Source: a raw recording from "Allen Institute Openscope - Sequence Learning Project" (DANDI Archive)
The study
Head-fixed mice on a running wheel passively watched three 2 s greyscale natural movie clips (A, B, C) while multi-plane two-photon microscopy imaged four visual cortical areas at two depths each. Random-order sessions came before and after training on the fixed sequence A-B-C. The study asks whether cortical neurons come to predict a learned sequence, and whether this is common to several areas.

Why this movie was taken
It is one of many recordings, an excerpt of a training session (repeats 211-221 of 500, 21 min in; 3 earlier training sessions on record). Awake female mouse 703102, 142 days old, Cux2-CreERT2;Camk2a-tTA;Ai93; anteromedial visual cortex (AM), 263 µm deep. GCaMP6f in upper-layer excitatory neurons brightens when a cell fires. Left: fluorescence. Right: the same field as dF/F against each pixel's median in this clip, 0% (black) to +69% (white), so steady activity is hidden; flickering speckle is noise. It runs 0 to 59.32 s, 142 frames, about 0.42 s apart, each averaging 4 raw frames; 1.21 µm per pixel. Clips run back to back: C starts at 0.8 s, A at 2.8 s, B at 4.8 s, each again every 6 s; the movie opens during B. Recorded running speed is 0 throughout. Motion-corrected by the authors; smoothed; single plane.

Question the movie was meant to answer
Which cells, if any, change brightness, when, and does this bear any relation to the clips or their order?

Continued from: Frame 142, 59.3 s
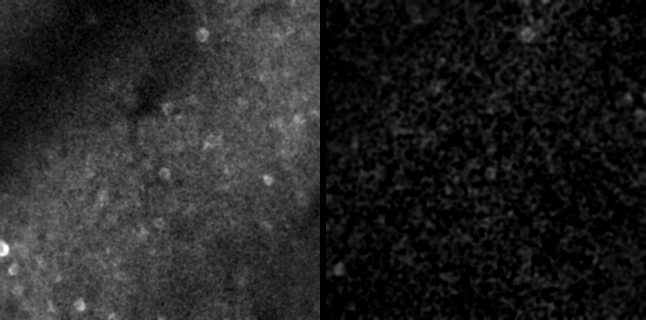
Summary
Upper-layer excitatory neurons in AM combine visual, recurrent and inhibitory input and fire sparsely. Spikes admit calcium, GCaMP6f brightens, and the signal fades over about 0.5-2 s as calcium is cleared. Throughout the movie, a few cells fired brief bursts while most stayed near their medians, with near silence at 14.3 and 56.4 s.

The most recurrent activity came from three central neurons at the change from C to A. One fired in the first half-second or so of A in all ten cycles (peaks of 35% to over 90%). A neuron 38 µm away, nearer the vessel shadow, led it in nine cycles and was silent in one. A lower neighbour followed more variably and sometimes fired in B too. Strength varied: strong around 9, 15, 39 and 51 s, weak around 33 s.

One edge cell fired as B ended, clearly in six cycles and strongly in the last three. Other bursts moved among vessel-shadow, edge and lower cells with little repetition. The isolated neuron burst in A in some cycles and in B at 17.7 s. Recorded running speed was zero, so running cannot explain these events.

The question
Largely answered. Individual neurons clearly brighten, and at least four are locked to the 6 s cycle: the central three around A's onset and the edge cell at B's end. Shifting each cycle at random almost never reproduces this (p below 0.001 for each), and testing 5 or 7 s cycles finds nothing. The background also rises 2-4% in every B while the tissue stays in place, from visually driven neuropil or stray display light.

Relation to order: the leading neuron was already rising in frames 0.1-0.3 s before A at 2.5, 14.7, 20.6 and 38.7 s, but never in a frame 0.3 s or more ahead. Late-C images or anticipation could explain this; each frame averages 0.42 s, so A's first moments are not fully excluded. A random-order clip of the same field a week later helps. There the constant neuron rose after all seven A presentations, whether B, A, C or grey came before, so it responds to A itself and needs no sequence. The edge cell fired at the end of B in two of six presentations and not elsewhere, which fits late-B images. The leading neuron did not fire around A there, even after C. It may depend on the trained order, or it may have changed over the week; one short clip cannot tell.

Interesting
1. The central neurons fire in a relay. The leader rose before or with the constant cell in all nine cycles they shared, and the lower neighbour never peaked before the constant cell. The order is fairly sure. The constant cell's firing without the leader at 45 s, and after grey in the random session, argues against an obligatory chain. Different preferred images are the simplest cause; faster imaging with frames shuffled, or one cell stimulated optically, would test it.

2. Response size varies while the clips repeat and the mouse stays still. The isolated neuron burst strongly near 15.6 and 45.4 s but was silent at 50.9 s, and the leader failed at 45 s. In V1, natural-movie responses across weeks likewise keep their timing while their gain changes [PMC8397750]. Arousal, adaptation or inhibition could set the gain here. I am confident of the variability, not the cause. Comparing responses with pupil size and manipulating local interneurons would test this.

3. Processes light with some strong somatic bursts and clear first (15.6-16.0, 17.7-18.1 and 39.1-39.5 s). This suggests back-propagating spikes and faster clearance in thin dendrites, though faint processes may simply sink into noise sooner. I am moderately sure. Fast dendritic imaging with simultaneous somatic recording would test it.

